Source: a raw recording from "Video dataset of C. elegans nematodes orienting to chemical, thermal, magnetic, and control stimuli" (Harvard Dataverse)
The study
The authors film groups of wild-type (N2) day-1 adult C. elegans in chemical, thermal, magnetic and control conditions, and track centroids to compare migration strategies.

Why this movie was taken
It is one of several repeats of the chemotaxis assay, not chosen for its content. Nominally 20-30 worms are placed in a droplet at the centre of a 10 cm square of agar; they can crawl away only once it is absorbed, at an unrecorded time. The attractant diacetyl (0.1%) was painted along one plate edge, out of view, 25 min before the assay; its direction in the image is unknown. Single greyscale USB-microscope view, no fluorescent marker; worms are small bright curves. 360 frames, 5 s apart, about 30 min (inferred, no timestamps). Roughly 56 µm/pixel (inferred), showing only the central ~36 mm. Undulations are not resolved; worms merge when clumped and may leave or re-enter the view. Background subtraction dims static objects, including worms that stay put, and leaves dark halos around clumps. Fixed grid lines and dark marks are taken to be plate features, reflections or pen marks.

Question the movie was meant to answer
How do worms released at the centre move and distribute over time in a linear chemical gradient, and is there any directional bias?

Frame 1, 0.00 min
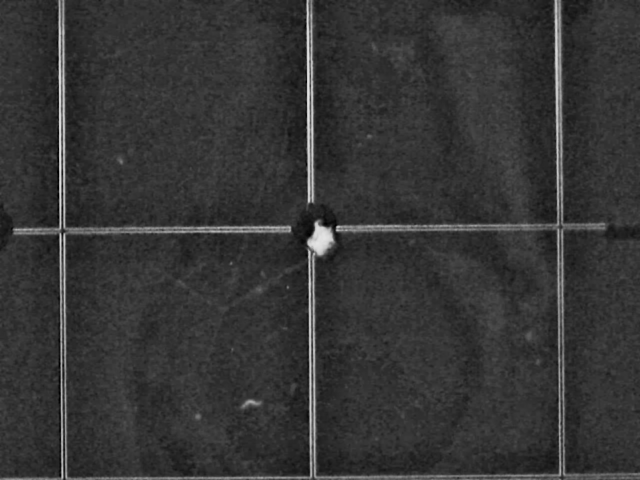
The system is a small group of well-grown adult *C. elegans*, each about 1 mm long, deciding where to crawl across agar in an odour gradient. From other work, diacetyl is detected mainly by the paired AWA neurons in the head, through the receptor ODR-10. Interneurons then turn the change in odour over time into steering: worms reverse and turn less while concentration rises, more when it falls, and also bend gradually toward the source. Body-wall muscle drives the crawl, typically 0.1-0.2 mm/s. The experiment asks whether these individual choices add up to a directional drift of the group, or only to spreading from the release point.

At the start, nearly all the worms are still together, forming one merged bright mass at the centre in which individuals cannot be counted. They are probably held by surface tension in the remaining droplet, or clustered where it has just soaked in; the dark surround is partly a subtraction halo, so it cannot settle which. One curved, worm-sized body lies alone about 10 mm away. If it is a worm from the droplet, it got free before recording began, so release may already be under way. One escapee says nothing yet about directional bias.

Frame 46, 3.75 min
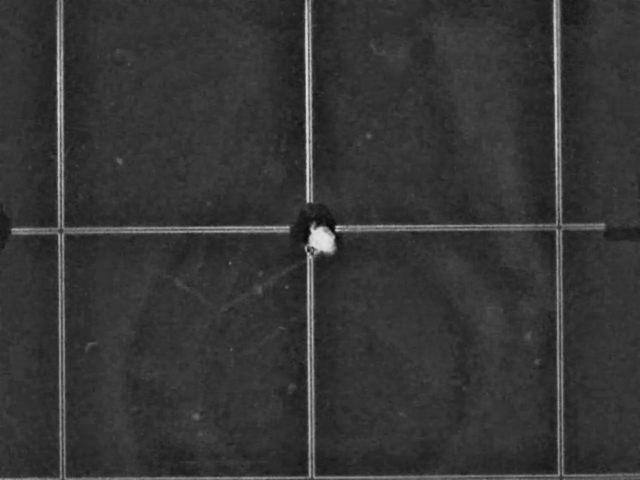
The worms in the central group are active but still confined. The clump keeps changing outline around nearly the same spot: it rounds up, stretches and rounds again, while thin, worm-width projections appear at its edge and do not stay. This argues against immobile worms and suggests bodies bending against each other in a film of liquid, with surface tension probably pulling them back; mutual clumping on wet agar remains possible. A small loop beside the clump since about 3.4 min may be a curled worm, but no second worm has clearly escaped.

The lone body is a crawling worm. It went straight out of view within 25 s, near 0.2 mm/s. A worm entered over the same edge at 1.58 min, about 4-5 mm from that exit, so it is probably the same animal returning. It then crawled at about 0.2 mm/s but kept curling and changing heading, so it covered over 20 mm of path while ending about 14 mm from the centre. In this movie a lone worm can therefore move at full speed and still make little progress. One such path with an unknown odour direction cannot show chemotaxis.

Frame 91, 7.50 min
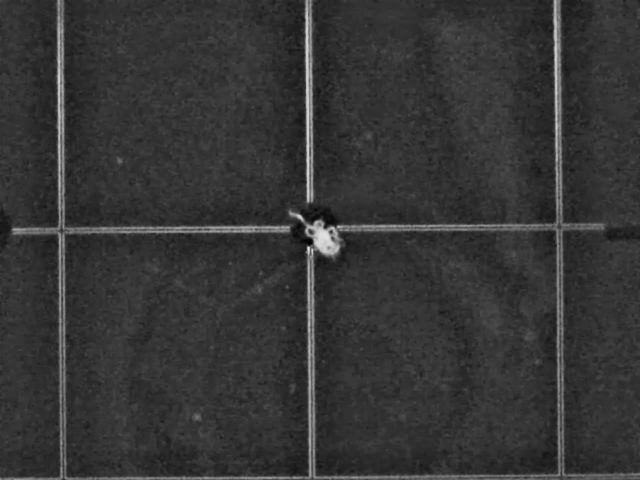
The central worms remain held together, but the group is beginning to open up. Its outline keeps changing around almost the same spot, and loops of bent bodies recur from about 4.4 min. At 5.33 min a strand pushed out on one side and was gone 5 s later. By 7.50 min another thin strand extends roughly 1.5 mm on a different side. That is rather long for one adult, so it may be two worms partly overlapping. Its base still joins the clump, so this is an attempted exit, not yet an escape. Draining liquid is probably weakening the capillary pull that bundles wet worms and letting bodies grip the agar, although chance pushing could do the same. The small loop noted beside the clump is gone, with no second worm seen leaving.

The lone worm crawled about 15 mm of path in 80 s, near 0.2 mm/s, but curled and turned several times, so it gained only about 7 mm. It reached the edge of view at 5.08 min and left. With most worms unreleased, directional bias cannot yet be judged.

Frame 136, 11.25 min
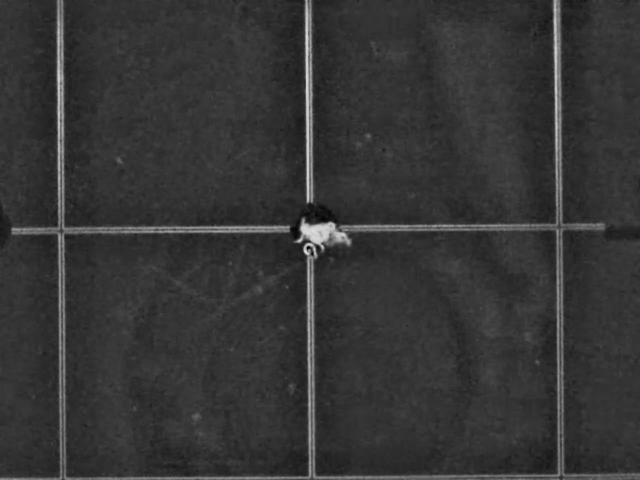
The central worms now break contact with the clump but do not get beyond its immediate surroundings. The strand of 7.50 min came free as a single worm by 7.58 min. It crawled round the border of the dark disc, only about 1.5 mm from the disc's centre, and merged with the clump again by 8.00 min. A second worm came loose near the same place at 9.00 min, swept round the border in the opposite sense and was back by about 9.3 min. Following the border instead of crossing it suggests a barrier there, probably the meniscus of the remaining liquid, which lets a worm leave its neighbours but not the wet patch. Attraction back to the group could also contribute.

The clump rounded up around 10.00 min, then bodies projected on several sides by 10.67 min. A body again lay loose at the border at 11.00-11.17 min. By 11.25 min the group stretches to roughly 3 mm and a spiral body lies almost free beside it. Its traced length, about 2 mm or more, exceeds one adult, so it is probably two worms end to end. Exits on changing sides suggest local mechanics, rather than odour steering, currently set direction.

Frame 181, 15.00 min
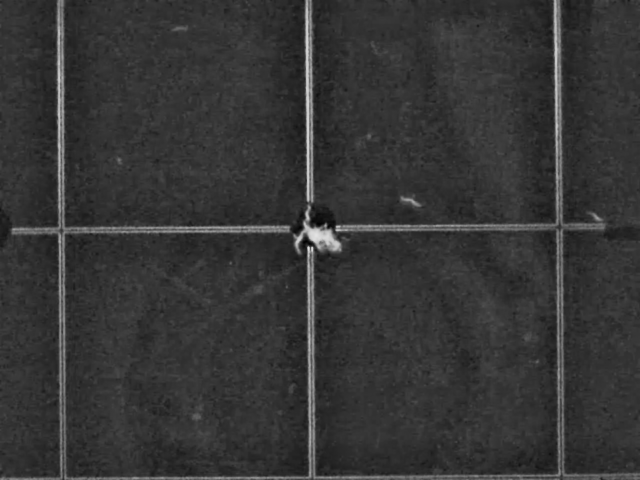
Worms have begun leaving the central group one after another, so the system is passing from trapping to dispersal. The spiral was gone within 5 s, back into or against the clump. A worm came free at 12.33 min, wandered a few millimetres out and was probably back by 12.75 min. The first lasting escape followed at about 12.4 min, and four worms were out at 13.75 min. At 15.00 min three are in view; the latest, 5-6 mm from the clump, is probably the fifth lasting escapee. Free worms crawl at about 0.23 mm/s, normal for adults on agar, so the earlier hold was probably mechanical rather than failing muscle or motor circuits. Draining liquid probably lets worms pull free singly, though individual differences in timing could contribute.

Escapees leave on several sides. One that left into the less-used half turned, crossed the midline and left view at about 14.4 min; another turned repeatedly in that half for more than a minute. One ran directly outward through the other half and left view by 15.00 min. Five or so worms cannot separate odour steering from chance or exit geometry. The clump still holds most of the group and sends out thin bodies on opposite sides.

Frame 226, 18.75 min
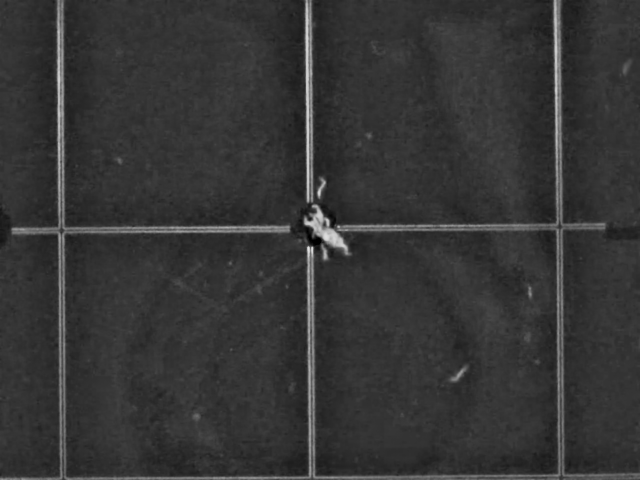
Release has become a steady trickle: worms keep peeling off the central group and crawl freely once clear of it. About six further exits occurred, and one more worm came out at about 16.4 min only to merge again within 20 s. Four worms are now free. They crawl at about 0.24 mm/s, so locomotion on agar looks normal.

The remaining clump contracted at about 15.67 min, then bodies splayed out on several sides by 16.00 min as two worms pulled away on opposite sides. It is now elongated, with single bodies easier to distinguish, probably because the liquid film is thinning.

Every free worm has been in the half with more escapees since about 16.5 min, partly because worms turned into it. The one that left on the other side rolled up about 3.5 mm out at 16.33 min, probably an omega turn, crossed below the clump and ran to the edge of view through the favoured half. A distant worm also crossed out of the less-used half, close to the edge of view. Turning into one half would fit odour steering through AWA, but two animals could do this by chance, later exits were mostly on that side, and the source direction is unknown.

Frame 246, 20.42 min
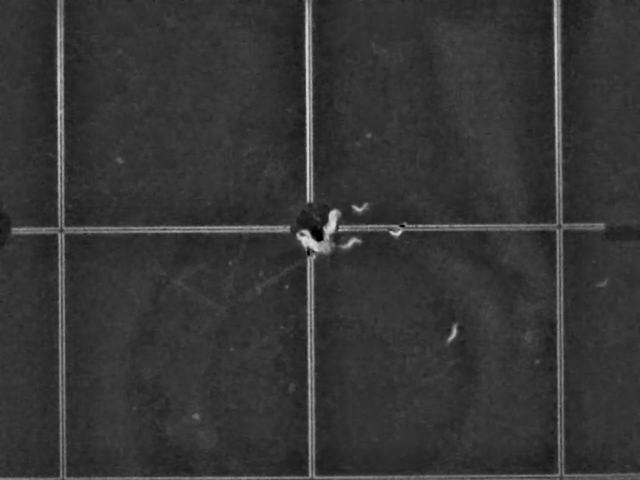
Worms are now leaving the group faster, but they are also coming back, and the remaining group is spreading off its original spot. Five worms are free at 20.42 min, three of them within about 5 mm of the group. The rest form a loose arc along one side of their former footprint, with its middle vacated. The liquid that bundled them has therefore probably mostly soaked in or shifted, letting bodies push against agar. The hold is not fully gone: the worm just beyond the clump at 18.75 min merged with it again within 15 s. A distant worm also turned round about 12 mm out, crawled back near 0.26 mm/s and touched the clump by 19.59 min. Its return was active crawling, not capillary pull, though a film could have held it on contact.

All five free worms again lie in the favoured half. A new leaver that emerged near the midline turned into that half, covering about 9 mm in 35 s (near 0.25 mm/s, brisk crawling). Another distant worm headed to the midline near the edge of view, then turned back and left. The skew has persisted, consistent with odour steering, but the group's own shift toward that side could also favour exits there.

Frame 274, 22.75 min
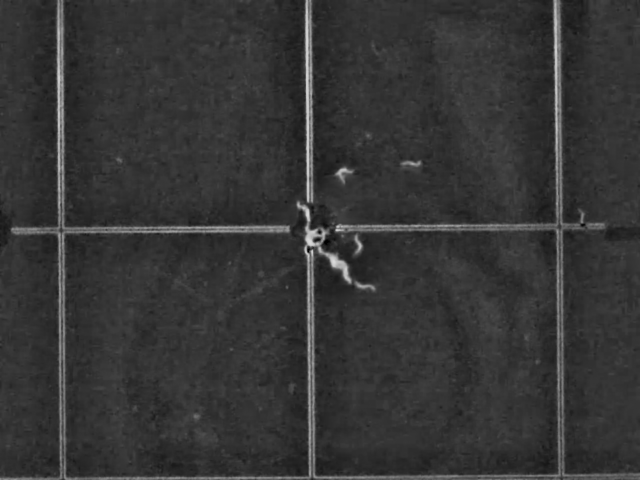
The central group is now shedding individual crawlers faster, so the hold of the liquid is weakening. About eight worms are free by 22.00 min, the most so far. By 22.75 min the core has shrunk to a small ring of bodies, with a file of probably three or more worms trailing about 4 mm out of it. They may be leaving in succession while a residual film still links them.

The skew noted earlier weakened for a while: at 21.59-22.00 min two worms were in the less-used half. One probably re-entered from outside the view, crawled inward, then turned back and was gone by 22.34 min. The other curled into a U about 5 mm from the group, then headed back and probably rejoined it. That resembles the sharp reorienting (omega) turns which, in other work, become likelier as attractant falls, but such turns also occur spontaneously. All clearly separate worms are again in the favoured half, which remains only suggestive of odour steering.

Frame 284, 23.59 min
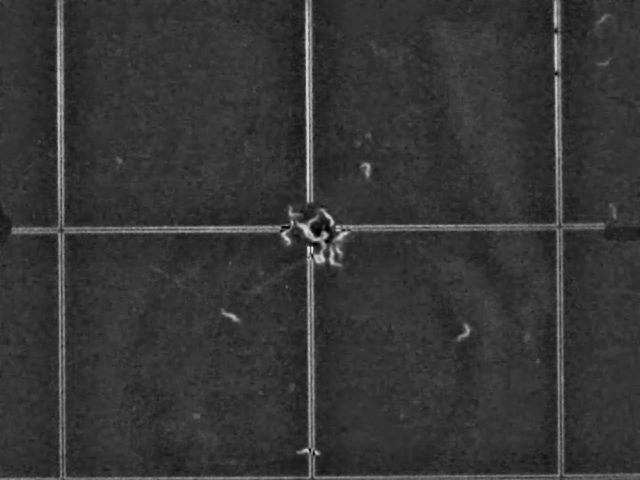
The central group is now loosening into individual bodies, and the direction of exits is broadening. The file noted at 22.75 min did not leave as a unit. Its leading worm crawled free by 22.92 min, a second probably followed by 23.17 min, and the rest drew back. At least eight bodies are now splayed around the former mass, probably because the liquid film has thinned and wet contact links fewer of them, although active reversals would also pull a file back.

Both leavers crawled at about 0.2 mm/s. The second crossed the midline into the less-used half, and the first curved round to reach the midline about 12-13 mm from the release point. Another worm moved about 9 mm in 35 s through the favoured half, while its former neighbour stayed nearly in place and bent into a hook, probably reversing or turning. Such contrasts suggest that individual turning choices now matter more.

Five of about seven free worms remain in the favoured half, so the skew is weaker and still cannot establish chemotaxis.

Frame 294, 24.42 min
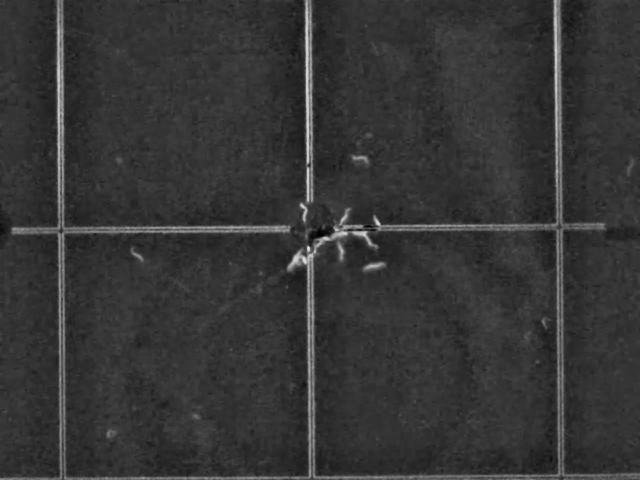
Individual steering choices now dominate the free worms, and these choices do not share one direction. One worm crossed from the favoured half just past the midline, became a compact loop at 24.17 min, then covered about 4 mm back within 15 s. That probably was an omega turn, since a plain reversal is usually shorter. Farther out, one worm crawled to the edge of view near 0.25 mm/s, while another curved along the edge and then about 3 mm back toward the centre. The worm last seen at the midline, about 12-13 mm from the release point, ran about 11 mm deeper into the less-used half.

The core is stretching into a chain about 5 mm long beside its vacated footprint. It fused into a hooked band around 24.00 min before splaying, so wet contact probably still links bodies. One worm left into each half; one of two then in the less-used half probably rejoined. About four of six clearly free worms occupy the favoured half, but their opposing headings weaken the case for odour-driven drift.

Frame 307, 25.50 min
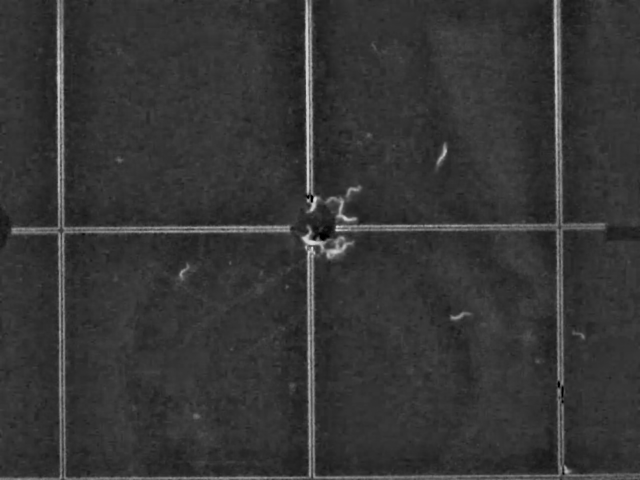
The central group is exchanging worms with the surrounding agar rather than simply emptying. One worm crawled about 4 mm into the less-used half, then came back and probably rejoined by 25.34 min. Two more lingered just outside the group on that side, one curling into a ring, and both were gone from there by then. N2 worms are only weakly social in other work, so residual film probably recaptures bodies that touch it. By 25.50 min the core has reopened into bundles and touching chains around the former footprint, mostly on the favoured side.

Two or three leavers ran outward into the favoured half at roughly 0.2-0.3 mm/s. One of them had first emerged in the less-used half, crossed the midline at about 24.9 min and kept going, about 10 mm in 45 s. Of the two distant worms in the less-used half, one left view at about 25 min and the other traced a broad loop, making little net progress. About five of six well-separated worms are now in the favoured half. Outward runs there and turn-backs opposite would fit odour-modulated turning through AWA, but recapture, the off-centre core and small numbers could also explain it.

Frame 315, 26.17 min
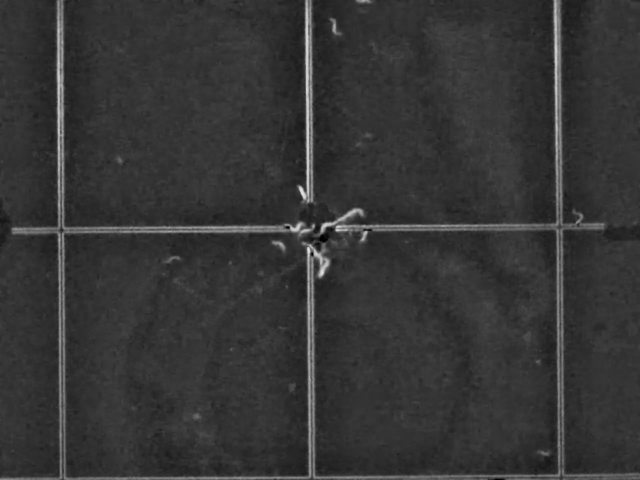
The central group is coming apart into separable crawlers, but contact still recaptures some. Between 25.84 and 26.09 min bodies splayed out all around the footprint. By 26.17 min short bodies lie detached or nearly so on opposite sides, two of them just in the less-used half. The core again spans its former centre, so the off-centre position that could have favoured exits to one side has lessened.

Two worms left in succession into the favoured half, crawling about 0.25 mm/s along similar, gently curving paths that run almost parallel to the midline. A third followed, paused and curled about 4 mm out, then probably met a chain of bodies and rejoined. Another ran outward in a different direction at about 0.2 mm/s. Shared odour cues or worm tracks could align successive leavers, as could chance.

The distant worm in the less-used half coiled at 25.59 min, ran 2 mm, then drifted back, suggesting frequent reorientation. The favoured half still holds most distant worms, but their divergent headings do not reveal a gradient direction.

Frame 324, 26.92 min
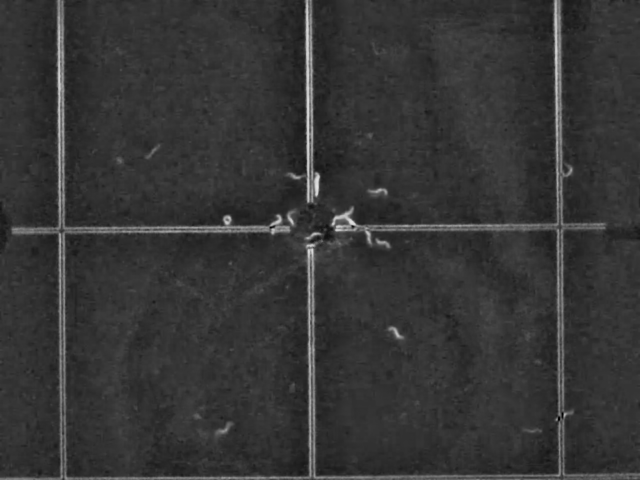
The central group has now split into single worms and small touching bundles around an almost vacated footprint. Capillary bundling has therefore probably lost most of its hold, although several leavers still turn back within a few millimetres, and a forked contact remains beside the footprint.

Movement is spreading into both halves. One worm from the group ran about 10 mm into the less-used half on a smoothly curving path, near 0.23 mm/s. The distant worm there stopped looping and probably began a straighter run at similar speed. A third crossed the midline and by 26.92 min had curled into a ring about 5 mm out, probably an omega turn. Another crossed farther away, turned back, then was lost. In the favoured half, one worm ran outward then curved round, and two distant worms turned back on themselves.

Of about eight clearly separate worms, roughly three now occupy the less-used half. The skew is weaker and turns occur on both sides, so the pattern resembles dispersal by runs and turns; weak AWA-driven bias remains possible.

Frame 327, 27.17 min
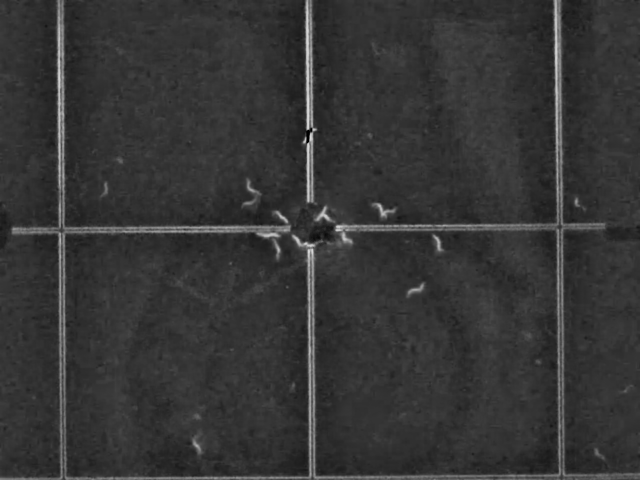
The former group is now mostly single worms and brief pairs around an empty footprint, and behaviour depends on whether each worm is running or turning. The worm curled into a ring in the less-used half uncurled and crawled about 2.5 mm back toward the footprint, consistent with an omega turn that reversed its heading. In the favoured half, another bent into a V at 27.00 min, then headed away on a new course. The far hooked worm straightened and ran about 2 mm.

Others ran without turning: one near 0.3 mm/s, and two close to the edge of view, both outward at about 0.27 mm/s. One left the group almost along the midline.

Two pairs met 3-4 mm from the centre, one on each side, so contact is not confined to the footprint; chance collisions or water films carried on bodies could explain it.

Five of seven distant worms are in the favoured half, partly because one turned back. Outward runs there fit AWA-guided bias, but 15 s cannot separate it from random runs and turns.

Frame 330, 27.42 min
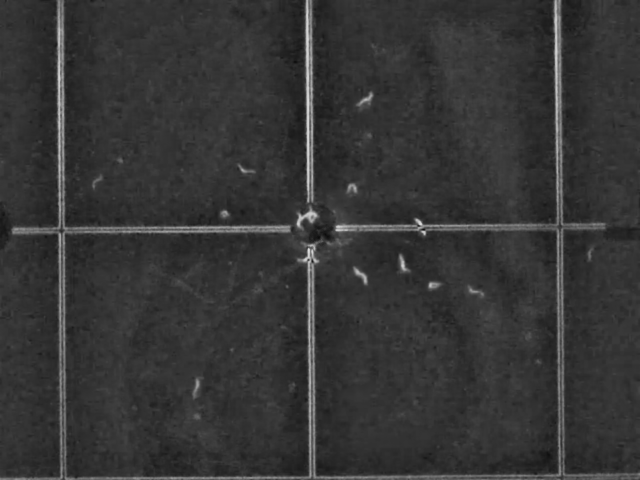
Worms in the two halves are now behaving differently, with mostly outward runs in the favoured half and more turning back in the other. In the favoured half, the worm that left along the midline curved inside it and covered about 4 mm in 15 s. The touching pair separated, and a leaver from the footprint followed at about 0.27 mm/s. Turns occur there too: one worm bent into a U, met a neighbour, then became compact, and another leaver is now hooked.

In the less-used half, the former pair each curled into a ring, and one has already headed back toward the centre, probably after an omega turn. A third curled near the footprint and probably returned, and the farthest reversed its course. One worm ran steadily parallel to the midline.

About eight free worms now occupy the favoured half against four. This fits AWA-modulated turning better than simple spreading, but contacts, small numbers and the unknown source direction prevent a conclusion. Residual contact still holds a few bodies together.

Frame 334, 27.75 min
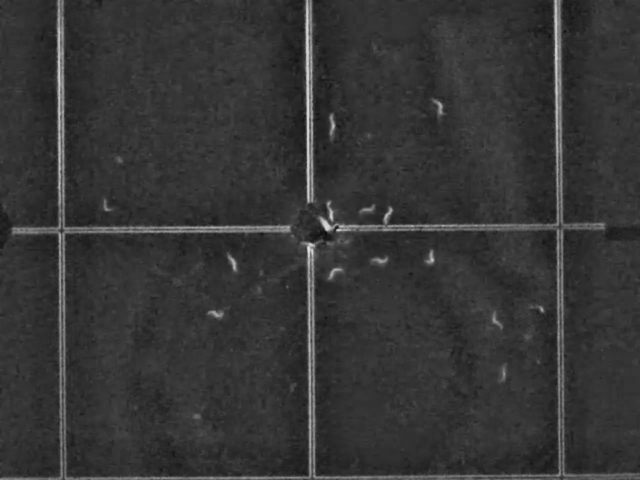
The footprint is nearly empty, with one or two bodies still touching at its rim, and the skew toward the favoured half has grown to about ten worms against three. Part of the gain came from steering rather than exit geometry: the worm already heading back from the less-used half crossed the midline and continued about 2 mm beyond it, covering roughly 6 mm in 20 s (0.3 mm/s). The ringed worm uncurled and crawled on within the less-used half, probably completing an omega turn, while another there came about 4 mm back toward the level of the centre.

The contrast between halves has persisted. About two thirds of movements in the favoured half went outward, against under one third in the other, although worms just leaving the footprint add to the first figure. In the favoured half, two worms ran outward on similar paths at 0.2-0.25 mm/s and a third arced outward, but a worm near the edge curved inward about 4 mm. Several others met, separated or turned within 5 mm of the centre. The distribution fits AWA-modulated steering, but exceptions in both halves, small numbers and the unknown odour direction still allow chance.

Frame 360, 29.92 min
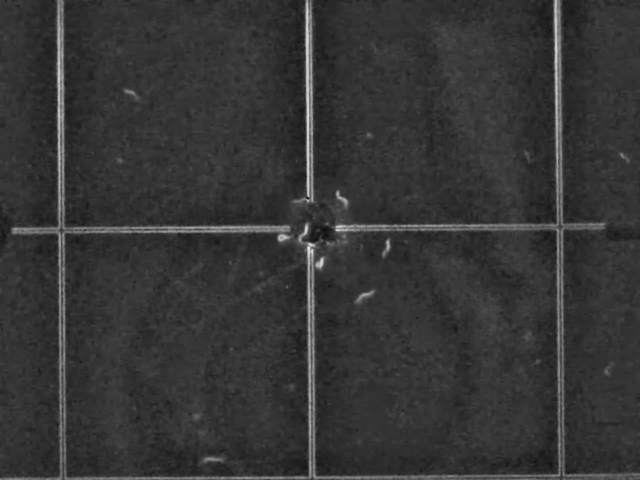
The worms are now circulating around the release point as well as dispersing. Around 28.0-28.2 min three or so bodies touched in a chain at the footprint's rim on the favoured side, and by 28.42-28.75 min bodies lay at its rim on both sides. By 29.17 min it is empty, yet about five worms, two or more touching, gather 2-5 mm away in the favoured half. Twenty-five seconds later they are separate, two of them compact, probably coiled in turns. By 29.92 min about seven worms lie within 5 mm of the centre, on both sides, one within the footprint and one ringed beside it. Brief contacts suggest capillary bundling has mostly ended, so these returns probably reflect frequent turning. Local search or residual droplet cues could contribute.

Other worms ran outward and left view, mostly in the favoured half. One in the less-used half approached the centre, then crawled about 10 mm outward in 45 s (near 0.2 mm/s); another probably re-entered and headed inward.

The split swings quickly: about eight to one at 29.17 min, then about seven to five at 29.92 min as worms left or came back to the centre. AWA-driven bias remains possible, but unseen leavers and the unknown source direction leave it undemonstrated.

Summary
Crawling worms probably sense diacetyl mainly through AWA neurons and, from other work, bias turns and bends toward rising odour. Here, probable capillary trapping delayed that behaviour. At 0.00 min nearly all worms formed one central mass; one lone worm crawled outside it and left view by 5.1 min. Until about 12 min the mass kept reshaping. At 7.6 and 9.0 min single worms came loose but only followed the border of the dark disc at the centre and merged again, so the worms were active but held, probably by a liquid meniscus. Lasting escapes began at about 12.4 min (about five by 15.00 min), at a normal crawling speed. Exits quickened from about 20 min as the group loosened, probably because liquid soaked in, although some leavers rejoined. By 26.92 min the group was single worms and small bundles around a nearly vacated footprint. Runs, sharp turns and returns then dominated. Worms crossed between halves, some left view, and by 29.92 min about seven remained or had returned within 5 mm of the centre.

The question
The movie answers this partly. It shows how the worms move and spread: confinement (0.00 min), staggered release (15.00 min), break-up (23.59-26.92 min), then outward runs mixed with turns and returns (29.92 min). Directional bias is suggested but not established. After release began, about three quarters of sightings of free worms were in one half. The split was about ten to three at 27.75 min and eight to one at 29.17 min, but seven to five at 29.92 min. Odour steering could produce this, as could exit geometry, the off-centre group, chance or unseen leavers. In one no-stimulus control of the same study the split reached about eight to two at 17.5 min and later evened out, so a skew of this size needs no odour. One diacetyl replicate was skewed about five to one toward the same side of a similar-looking arena, which could mean a shared source direction or a shared asymmetry. The source direction is unknown and identities are often inferred.

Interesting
1. Worms that were already free rejoined the group repeatedly (8.0, 9.3, about 12.7, 19.0, 19.6 and 22-25.5 min), one after crawling back from about 12 mm away. Residual film explains recapture on contact; the long return needs turning by chance, or attraction to worms or residue. Rejoining is moderately certain, its cause uncertain. Vary droplet volume, release worms singly, and compare with more social *npr-1* mutants.

2. Worms kept turning near the release point after it emptied (27.75-29.92 min). This could be local search, since worms off food reorient often at first and less later (PMC12310198), attraction to droplet residue, or recent release. Worms also lingered at the footprint late in a no-stimulus control, so diacetyl is not required. Displace the residue from the release point, and compare turning with time since release.

3. Crawling speed hardly changed: medians were 0.22-0.25 mm/s in every interval after release began. What differed between halves was heading: about 74% of movements went outward in the favoured half against 56% in the other. Fresh leavers inflate the first figure, and few animals contribute to the second. Worms can hold a course for tens of minutes without stimulus, but without a shared direction between animals (PMC3818405). Mark the source, swap its side and repeat the measure in controls.

